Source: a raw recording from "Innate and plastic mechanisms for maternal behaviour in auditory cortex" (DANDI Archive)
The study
The authors image calcium in excitatory or inhibitory neurons of the auditory cortex of female mice while playing pure tones, recorded pup distress calls or tempo-morphed calls. They ask how much cortical sensitivity to pup calls is innate, and how experience with pups and oxytocin shape it.

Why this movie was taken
It is one of many recordings made so that responses can be compared across stages of maternal experience. This C57BL/6 virgin female was co-housed with a mother and litter, tested for pup retrieval every 12 h, and imaged 48 h after her first retrieval. Prototypical calls (the most common interval between syllables) and non-prototypical calls were played; the session label lists calls j1a, j8a and j3a (j8a prototypical). Sound times are not stored. In vivo two-photon imaging, one grey panel: a calcium indicator (type not recorded) in excitatory neurons, brighter as calcium rises with firing. The clip has 230 frames, 0 to 58.62 s, about 0.26 s apart, from raw frames 899-1132 of 1220. A 5-frame (1.3 s) running mean and smoothing blur fast changes; flickering grain is photon noise. Motion and bleaching are uncorrected, contrast is fixed, orientation may be altered, and scale is unknown.

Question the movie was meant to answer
Which excitatory neurons, if any, change their calcium signal while pup calls are played, and how?

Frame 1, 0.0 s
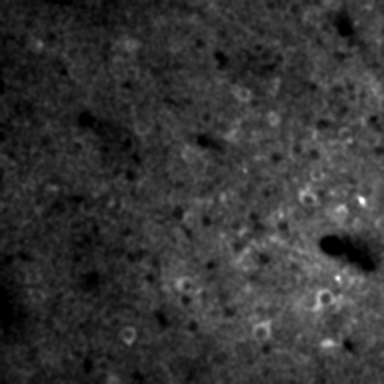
This is a plane of living auditory cortex in which excitatory neurons carry a calcium indicator. When such a neuron spikes, voltage-gated channels admit calcium, the indicator binds it and the soma brightens, then dims over about a second or more as pumps clear the calcium. Sound reaches these cells through thalamic and local excitatory input, shaped by inhibition; earlier work shows that maternal experience and oxytocin can shift that balance and strengthen responses to pup calls. The experiment asks which neurons in this newly retrieving virgin respond to calls of different tempo.

At this moment most of the population looks quiet or weakly active. A handful of somata stand out as rings, clearest below and beside the large vessel, because the indicator fills the cytoplasm but is kept out of the nucleus. Between them, the dim mesh is neuropil, the mixed signal of dendrites and axons. Vessels are dark because blood carries no indicator; the small dark spots are probably unlabelled cells, nuclei or capillaries in cross-section. A few compact bright bodies near the vessel could be active processes or simply indicator-rich or autofluorescent structures. One frame cannot separate high calcium from high expression, so these brightnesses serve only as a baseline.

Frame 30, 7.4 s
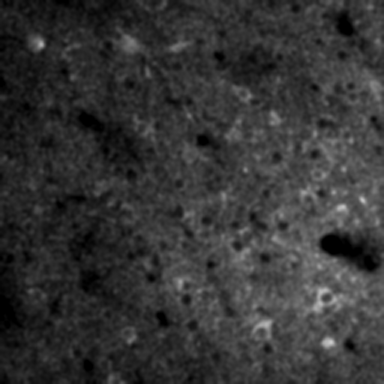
One neuron in the far upper-left corner fires in at least two bouts. Its soma is bright by 1.3 s, fades through 3.6 s as calcium is cleared, brightens again by 4.9 s and is still raised at 7.4 s. A fast rise with a slower fall is what a burst of spikes produces, so its faintness at 0 s reflected low activity rather than poor expression.

A soma-like patch to its right and several short processes nearby, probably dendrites, light on a different schedule. They rise by 4.1 s, before the soma's second bout, sag near 5.4 s as that bout peaks, and are brightest around 7 s, when thin neurites below them can also be traced. That offset argues against one shared input driving both. Any of this could be call-evoked or spontaneous, since sound times are missing. The pattern of vessels and nuclei barely changes, so focus explains little of it.

The two compact bodies flanking the large vessel dim, flash together between about 4.1 and 5.1 s and dim again, so constant autofluorescence cannot explain them; they could be branches of one active cell or processes sharing input. Most ringed somata show no clear transient.

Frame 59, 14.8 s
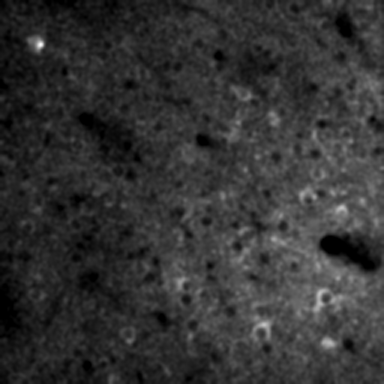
The upper-left neuron keeps firing in bouts while the neighbouring patch and processes fall silent. Its soma is dim at 8.7 s, bright by 10.0 s, partly faded at 12.3 s, then bright again at 13.6 and 14.8 s, as expected if new spikes repeatedly add calcium before clearance finishes. Focus is a poor explanation, because the tissue pattern around it looks much alike at 8.7 and 13.6 s while the soma differs strongly.

The soma-like patch to its right fades progressively and is almost gone by 11.3 s, consistent with calcium clearance without renewed firing. The nearby thin processes vanish sooner, by 8.7 s, perhaps because fine dendrites clear calcium faster. The soma and the patch therefore follow separate schedules.

A rounded body just above the large vessel, probably the cap of a soma, brightens by about a third to 10.0 s and fades over the next few seconds, a modest transient in a structure that otherwise stays steady. It is not one of the two compact bodies, which flicker only weakly and nearly together at about 9.5 to 10 s, so their pairing still holds. Most ringed somata stay steady, so any call response here is sparse.

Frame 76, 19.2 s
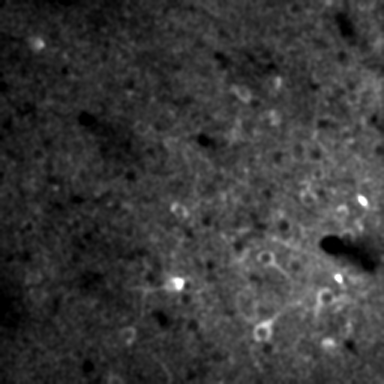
A small group of excitatory neurons becomes active almost together by 19.2 s, after seconds of near quiet. The soma below and left of centre, only weakly visible at 18.4 s, is now among the brightest, with thin processes, probably dendrites, lit beside it. A neuron left of the large vessel appears as a ring with a dendrite where there was only a dark spot, so that spot was probably the nucleus of a quiet labelled cell. The ringed neuron further below brightens along its dendrite, and fainter somata appear near the centre and above it. Focus may help outline processes, but the large vessel and its ringed neighbour barely change, so calcium entry after spiking is the better explanation.

The compact bodies flanking that vessel lead, starting faintly at 17.7 s and bright by 18.4 s. They rise together again, which supports one cell or a common input. The upper-left neuron nearly falls silent by 16.9 s, then partly recovers by 18.4 s. Shared drive, perhaps a call, could explain this clustering, as could a spontaneous network event.

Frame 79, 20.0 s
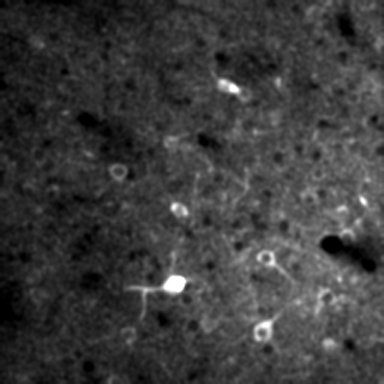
The activity that began by 19.2 s now deepens and recruits more excitatory neurons, while its earliest members drop out. The soma below and left of centre brightens until it saturates the display, and its branched dendrite fills in along with a second process rising from the cell. Calcium is therefore probably entering the dendrites too, as when back-propagating spikes open their voltage-gated channels.

In the upper centre, a neuron barely visible at 19.2 s brightens steadily beside a fainter ringed cell that does not follow it, so neighbours are not recruited alike. The soma near the centre and the ringed neuron left of the large vessel also rise, and a ring emerges farther left by 19.7 s. Meanwhile the upper-left neuron and both compact bodies fade.

This turnover suggests staggered recruitment, perhaps by a call or spontaneous network activity. The vessel's outline shifts slightly, so focus may help reveal the ring and thin processes, but hardly explains the large, selective soma increases. Averaging blurs true onset times.

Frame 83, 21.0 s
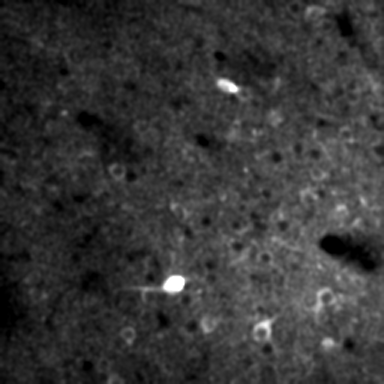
The brief wave of activity is ending in most of the recruited neurons, as firing slows or stops and calcium is pumped out. The neuron left of the large vessel loses its bright ring and dendrite steadily, returning by 21.0 s to a dark nucleus with a faint rim, which supports the earlier reading of a quiet labelled cell. The soma near the centre fades in parallel, whereas the far-left ring holds until about 20.7 s before dimming, and the lower ringed neuron is still clearly raised at 21.0 s. Cells therefore leave the event at different times.

Two neurons stay strongly active: the upper-centre soma and the one below and left of centre. The latter's branched dendrite fades while its soma remains saturated, perhaps because thin processes clear calcium faster; clipping could hide a somatic decline. A soma lower in the field is only now rising, so recruitment has not quite stopped.

The tissue's slight displacement, greatest near 20.0 s, has largely reversed by 20.7 s, so return to the original plane may exaggerate the loss of fine processes but cannot explain the somata that stay bright. Whether a call set these different durations remains unknown.

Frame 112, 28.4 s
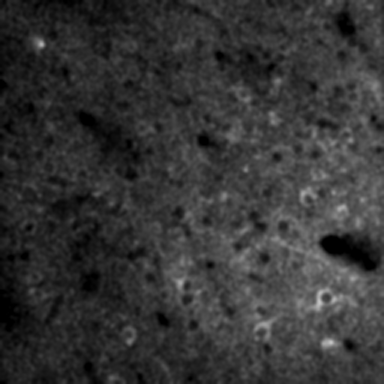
The last two strongly active neurons of the wave fall quiet, while others fire separately. The soma below and left of centre stops saturating, shrinks to a bright core by 22.3 s and is only a faint patch by 24.6 s. The upper-centre soma is still bright at 22.3 s, then largely gone by 23.6 s. Falling over seconds in tissue that otherwise looks similar, both fit calcium clearance after firing slows or stops.

The upper-left neuron, silent at 21.0 s, is active by 22.3 s as those two decline. It stays bright through 24.6 s, nearly fades by 27.1 s and recovers weakly at 28.4 s, so its bouts need not follow the wave. A soma lower in the field, faintly raised at 21.0 s, flares alone at 25.9 s and is nearly gone by 28.4 s. A thin process near the bottom lights briefly around 23.6 s.

At 24.6 s the short upper-left processes that accompanied the soma-like patch around 4 to 7 s light again in the same places, with a weak rise in the patch. Their recurrence as a set, in an almost unmoving plane, suggests branches of one cell. Activity is again sparse and staggered, with no clear link to a call.

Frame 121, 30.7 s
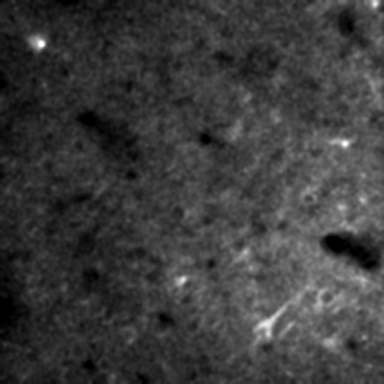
The upper-left neuron starts another firing bout, while the tissue probably moves abruptly relative to the imaging plane. Its soma climbs from 29.2 s, is bright by 29.7 s and stays so, before the wider scene changes, so calcium entry after renewed spiking fits best. A thin neurite below the large vessel also lights by 29.7 s, holds to 30.2 s and largely fades by 30.7 s, as a brief calcium event in a dendrite or axon could do.

By 30.7 s, many nuclear-sized dark spots and cell rings fade together, while larger vessels persist. The lower ringed neuron is replaced by a bright, branching base with a long dendrite, probably its own seen at a different depth, though calcium may add brightness. Bright processes emerging at the upper right are equally ambiguous. Movement of the animal could cause such a shift. It differs from the wave near 20 s, when the lower neuron brightened around the same dark nucleus and took about four seconds to fade, in tissue that had barely shifted.

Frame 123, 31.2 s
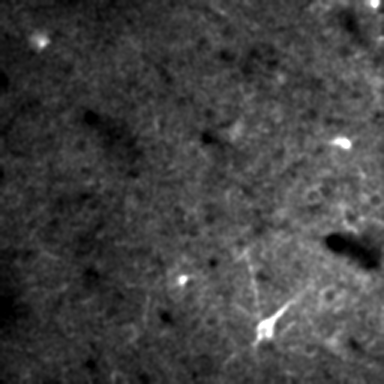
The lower neuron is probably firing, adding calcium to its soma and main dendrite while the tissue is still moving. Its branching base brightens through 31.0 s and largely saturates by 31.2 s, along with the first stretch of its long dendrite. The neighbouring ringed neuron grows fainter, so the gain is selective. This strengthens the calcium contribution I left open at 30.7 s, although a plane cutting more squarely through the cell could add to it.

A thin second process, barely traceable before, now runs up from near the soma. It is probably another dendrite, lit by back-propagating spikes or simply brought into the plane. Well above the large vessel, an elongated body that was not visible before 30.7 s swells to saturation; it lies far from the paired compact bodies, which stay dim, and could be a soma or thick dendrite entering the plane. A compact spot at the position of the soma that dominated the 20 s wave also brightens. Shared drive is possible, but these gains appear together with the shift, and small dark spots and rings re-emerging elsewhere show that focus is still changing. The upper-left soma stays active but softens. A call response cannot be inferred.

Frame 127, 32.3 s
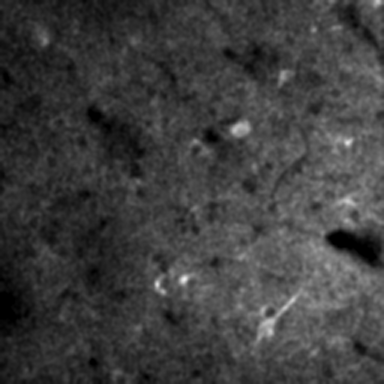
The tissue keeps moving relative to the imaging plane, so most of this turnover says little about firing. By 32.3 s a thin, curved capillary and several cell rings emerge right of and around the centre, while the ringed neighbour below the large vessel is lost.

The lower neuron stays saturated until 31.7 s, then its branching base and dendrite dim within about half a second and its second process disappears. Calcium clearance may contribute, but so fast and shared a loss fits leaving the plane better. The elongated body well above the large vessel fades with it.

A ring with a dark nucleus now appears beside that dendrite. The branching base still lies where the tissue's displacement should have carried the lower ringed neuron, so the new ring is probably a second cell at this depth, though frame averaging may be blending two levels.

A soma beside the small vessel above the centre, faint until now, brightens steadily from 31.5 s. It lies well below the upper-centre neuron of the 20 s wave and is a different cell. A crescent-shaped cell rim emerges below and left of centre, beside the fading spot that marks the 20 s wave soma, so it too is probably another cell. Renewed firing is possible in both. The upper-left soma declines gradually.

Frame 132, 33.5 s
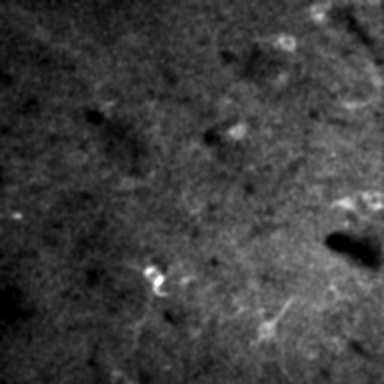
Several excitatory neurons appear active as others fade, but the tissue is still settling at a different depth, so only some of this is convincing firing. Below and left of centre, the crescent-shaped rim brightens to saturation and a small ring emerges against it from 32.8 s, saturating by 33.5 s. Thin processes, probably dendrites, become traceable beside and below the pair. Calcium entry after spiking probably contributes. The neuron that dominated the 20 s wave is not the source, because its faint remnant is still visible separately beside them; the two outlines could be adjoining cells or one cell blended across depths.

Ringed neurons also emerge at the upper right by 33.0 s and above the large vessel by 33.3 s. The curved capillary and the ring beside the lower neuron's dendrite fade meanwhile, so a plane shift explains much of this.

The soma beside the small vessel above the centre holds until about 33.0 s, then starts to dim, through calcium clearance or the changing plane. The upper-left soma is nearly lost by 32.8 s, through clearance or focus. This clustering is weak evidence for a call response.

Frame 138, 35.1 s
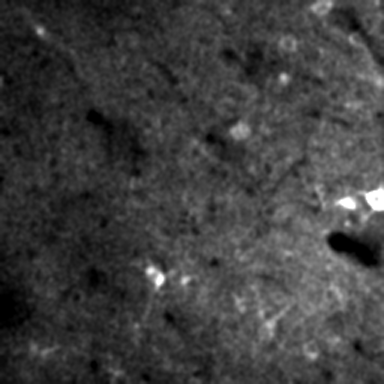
Two neighbouring excitatory neurons above the large vessel are probably firing strongly, loading their somata with calcium. The ringed one brightens from 33.8 s, before the wider scene sharpens, and its cytoplasm saturates by about 34.3 s, leaving its nucleus a small dark dot. Its angular neighbour follows closely and also saturates; both hold to 35.1 s. Calcium entry fits this sustained, selective rise better than focus alone, and shared input could explain the pairing. Allowing for the tissue's displacement, the angular cell lies where the rounded body brightened at 10.0 s, so it is probably that same soma cut at another depth.

The ringed neuron at the upper right dims by 34.3 s but keeps its outline, so calcium clearance probably contributes. The pair below and left of centre stays bright while its lower crescent disappears.

Around 34.6 s, capillary outlines, a long beaded neurite at the upper left and a compact body at the upper right emerge together, suggesting another plane shift. The lower neuron's fading is therefore ambiguous, as is any link to a call.

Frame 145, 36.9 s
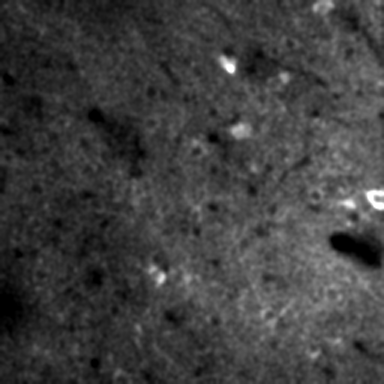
An excitatory neuron beside the dark vessel profile in the upper centre is probably starting to fire as the two strongly active cells above the large vessel diverge. It emerges as an elongated spot by 35.3 s, brightens steadily and saturates at its lower end by 36.3 s, then holds. It lies closer to that vessel profile than the upper-centre neuron of the 20 s wave, even allowing for the tissue's displacement, so it is a different cell. It leads most of the wider scene change, which favours calcium entry, but a plane shift could also bring an already bright soma or thick dendrite into view, and averaging stretches either onset.

The angular cell fades to a small bright remnant. Its ringed neighbour keeps saturated cytoplasm, but its nucleus opens from a dot into a broad dark area by 36.9 s, as the plane cuts through more of the nucleus or overlying glow falls. The tissue is probably moving: by 36.3 s the upper-right ring and beaded neurite are lost, while many nuclear-sized dark spots return.

Below and left of centre, the pair dims gradually, through calcium clearance or defocus. The soma beside the small vessel above the centre brightens modestly, so any drive is selective, with no demonstrable call response.

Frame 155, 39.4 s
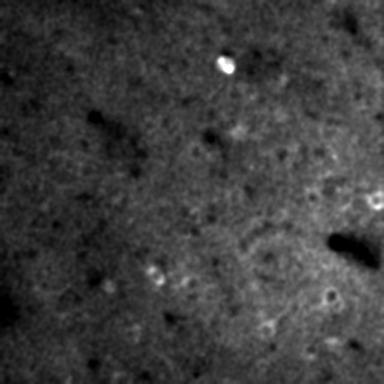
The neuron beside the dark vessel profile in the upper centre probably keeps firing, since its soma stays saturated throughout. Its broadening into two lobes by 39.4 s could be more calcium or a different cut through the cell, and clipping hides any smaller rise or fall.

The ringed neuron above the large vessel thins by 37.6 s, brightens again from 38.1 to 38.9 s, then dims. The pair below and left of centre follows the same course, more weakly. Shared bouts of input could link them, but the plane is moving: between 37.6 and 38.7 s a thin capillary fades, the upper-right soma disappears, and the ringed neuron below the vessel returns beside the lower neuron's branching base. Synchrony is therefore weak evidence for common drive or a call.

The angular cell is almost gone by 38.1 s, having faded before most of this change, so calcium clearance probably contributes. The soma beside the small vessel above the centre holds to 37.6 s, then fades gradually, through clearance, defocus or both.

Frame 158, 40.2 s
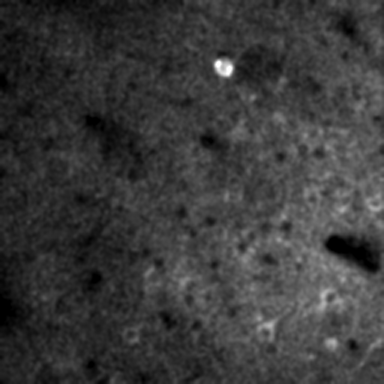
The neuron beside the dark vessel profile in the upper centre probably still holds high calcium, while the plane slips to a different level through it. Its two saturated lobes round out by 39.9 s into a bright rim with a dimmer middle by 40.2 s, as expected if the plane now reaches the nucleus. This favours a soma over the thick dendrite I left open at 36.9 s, and the two lobes were probably parts of one cell.

The ringed neuron above the large vessel falls to a faint arc within about half a second, and the pair below and left of centre nearly vanishes with it. Meanwhile the lower neuron's base sharpens into an angular soma with a dark nucleus, continuous with its dendrite, a small ring clears at the lower left, and a neurite appears at the lower right. Vessels and cells also slide slightly together, so tissue movement explains most of this, perhaps with some calcium clearance. No call response can be read from it.

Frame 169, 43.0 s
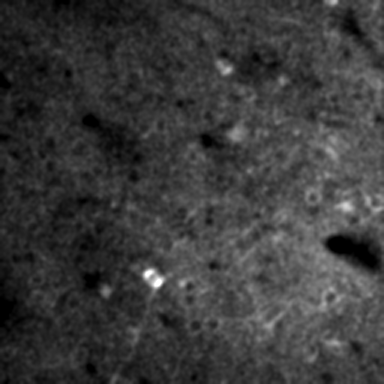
One neuron below and left of centre is probably firing again as the neuron beside the dark vessel profile in the upper centre quietens. The first reappears as a ring around a dark nucleus by 40.7 s, while its surroundings look much the same, so calcium entry is likely. It dips clearly around 42.0 s, as calcium clearance would do, then brightens to near saturation in two lobes by 43.0 s, with a thin process, probably its dendrite, traceable below it. The ring-to-lobes sequence suggests that the "pair" I described from 33.5 s was probably one cell.

The upper-centre neuron dims steadily from 41.2 to 42.0 s, before most dark nuclei disappear elsewhere, which fits calcium clearance as its firing slows or stops; its lack of saturation now makes the decline readable.

By 42.5 s the plane is probably shifting again: the lower neuron's nucleus gives way to its dendritic base. The somata brightening above the large vessel and near the small vessel above the centre, and the final flare below, are therefore less certain. Opposite changes in two neurons argue against uniform drive, but reveal nothing about calls.

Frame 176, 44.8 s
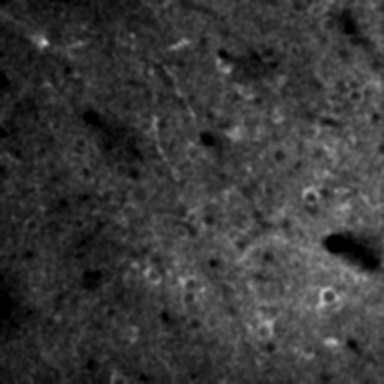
The neuron below and left of centre is probably ending its firing bout as the upper-left neuron begins another. The first stays saturated to 43.5 s, then fades to a thin ring around its nucleus by 44.8 s. Because that outline stays traceable, calcium clearance probably contributes, and the lobes resolving into one ring support a single cell. Its dendrite, however, is lost by 44.0 s, as dark nuclei, a curved capillary near the centre and the rings around the large vessel clear together. The plane is therefore probably moving too and may hasten the decline.

The upper-left soma emerges at 44.0 s and brightens to 44.8 s, partly because the plane has returned to its level. Two long, beaded neurites and shorter processes nearby light mainly from 44.5 s. These are the processes that lit around 7 s, and in part at 24.6 s, then dimmed while the plane hardly moved, so renewed calcium entry into one cell's branches is likely, though continued settling could help reveal them.

The neuron beside the upper-centre vessel profile brightens to 44.0 s, then dims. These offset changes show no clear call response.

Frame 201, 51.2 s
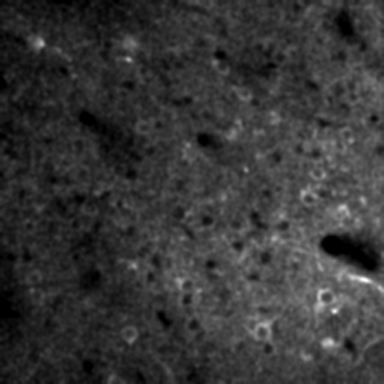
One neuron in the upper left probably fires strongly enough to load much of its branching arbor with calcium. The two beaded neurites brighten together to 48.1 s, when a faint forked link joins them and both can be traced up to a soma-like patch with other short processes. The short processes on either side of the patch rise and fall almost as one. That convergence and shared timing favour dendrites of one cell. The patch peaks around 48.1 to 49.1 s and is still visible at 50.2 s, when the neurites are gone, as expected if thin branches clear calcium faster; the same order was seen between 7.4 and 8.7 s. The tissue creeps back slightly over this time, which may add to the loss.

The upper-left soma peaks earlier, at 45.8 to 46.8 s, and has largely faded by 49.1 s, so it is probably a separate cell on its own schedule; it is rising again by 51.2 s.

The compact bodies flanking the large vessel flash together at 48.1 to 49.1 s, the upper one outlasting the lower by about half a second. A long neurite lights below the vessel by 51.2 s, probably through calcium entry because its surroundings stay steady. Staggered timing again shows no clear call response.

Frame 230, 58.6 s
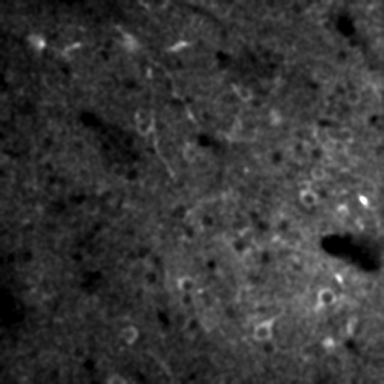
Two paired compact structures beside the large vessel probably receive calcium in repeated shared episodes, while most excitatory somata stay quiet. Both brighten from 52.5 s, saturate by 54.8 s, disappear by 57.3 s and return by 58.6 s. The nearby rings persist throughout, so focus alone is a poor explanation, although the tissue slips slightly around 56 to 57.5 s. They have brightened together in every clear episode so far, which fits processes of one cell or a shared input; no soma outlines either body.

The upper-left soma fires on another schedule: it is brightest at 52.5 to 53.8 s, nearly fades by 57.3 s, then partly recovers. The long neurite below the vessel is mostly gone by 52.5 s.

The soma-like patch to its right brightens from about 55 s, when short processes beside it light briefly. The processes fade by 56.3 s while the patch stays raised, and by 58.6 s they and the long neurites reappear around it. This again suggests one cell's dendrites, though a plane shift may help reveal them. The clip ends with sparse, staggered activity; without sound times, none can be assigned to a call.

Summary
Excitatory neurons in auditory cortex integrate thalamic and local input, shaped by inhibition. Their spikes open calcium channels, so the indicator brightens in the soma and then fades over seconds as pumps clear calcium. Here activity was sparse and staggered. An upper-left neuron fired in repeated bouts whenever its level was in view. Beside it, a soma-like patch and its branches lit on a separate schedule (4 to 8, 24.6, 44.5 to 50, 55 and 58.6 s). From 17.7 to 24.6 s several cells were active in a loose wave. Its strongest members, in the upper centre and below and left of centre, still shone at 21.0 s while others had faded.

From about 30.5 to 44.8 s the tissue repeatedly moved to other depths, so many changes are ambiguous. The cells that then shone were mostly different ones: a soma beside the small vessel above the centre (about 31 to 39 s), one beside the upper-centre vessel profile (about 35 to 42 s) and one just left of the wave's strongest soma (about 33 to 44 s). By 58.6 s the plane again resembled 0 s, with upper-left neurites and two compact bodies lit while most ringed somata stayed steady.

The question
The movie answers this only partly. It shows that a few excitatory neurons change their calcium signal, but not whether calls caused it. The best evidence is 19.2 to 24.6 s: two somata rise strongly and then fall over seconds, and the lower ringed neuron brightens around an unmoved nucleus. The wave coincides with a slight displacement, but that had largely reversed by 20.7 s while these cells stayed bright. The upper-left neuron's bouts (1.3 to 28.4 s) are also convincing, in a plane that was otherwise nearly still. Most ringed somata show no clear transient. Changes around 32.3 and 40.2 s are mixed with movement. Without sound times, evoked firing, spontaneous firing and call preference cannot be separated, and one animal cannot show an effect of experience.

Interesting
1. The two compact bodies flanking the large vessel brighten together in every clear episode (4.6, 18.7, 49, 54.8 and 58.6 s, weakly near 9.7 s); while the plane is steady their signals correlate at about 0.9. They are probably branches of one cell, or processes sharing one input. Confidence is fairly high that they are related and low on identity. A volume stack with single-cell filling, or fast multi-plane imaging, would test this.

2. Most of the strongest responders were faint at rest, whereas the clearest resting rings rarely changed; the lower ringed neuron is an exception. Few, strongly firing cells may carry most activity. After sound training in other mice, about 5% of layer 2/3 auditory neurons gave strong bursts to the learned sound [PMC7459331]. Heavy indicator expression could instead mask transients, but the rings keep dark nuclei, whereas in earlier work impaired responses were reported in nucleus-filled neurons [PMC9699699]. Confidence is moderate in the pattern and low on cause. Motion-corrected, baseline-normalised traces with targeted electrical recording would test it.

3. The plane jumps near 30.5 s and again looks similar to the start by 58.6 s, suggesting movement rather than one-way drift. In other awake mice, axial shifts of several micrometres can occur and change the brightness of small structures [PMC7318612]. Confidence is fairly high in displacement and low that the animal moved or became aroused. Pupil and body video, sound times and a structural marker could test whether calls trigger movement and whether arousal alters firing.

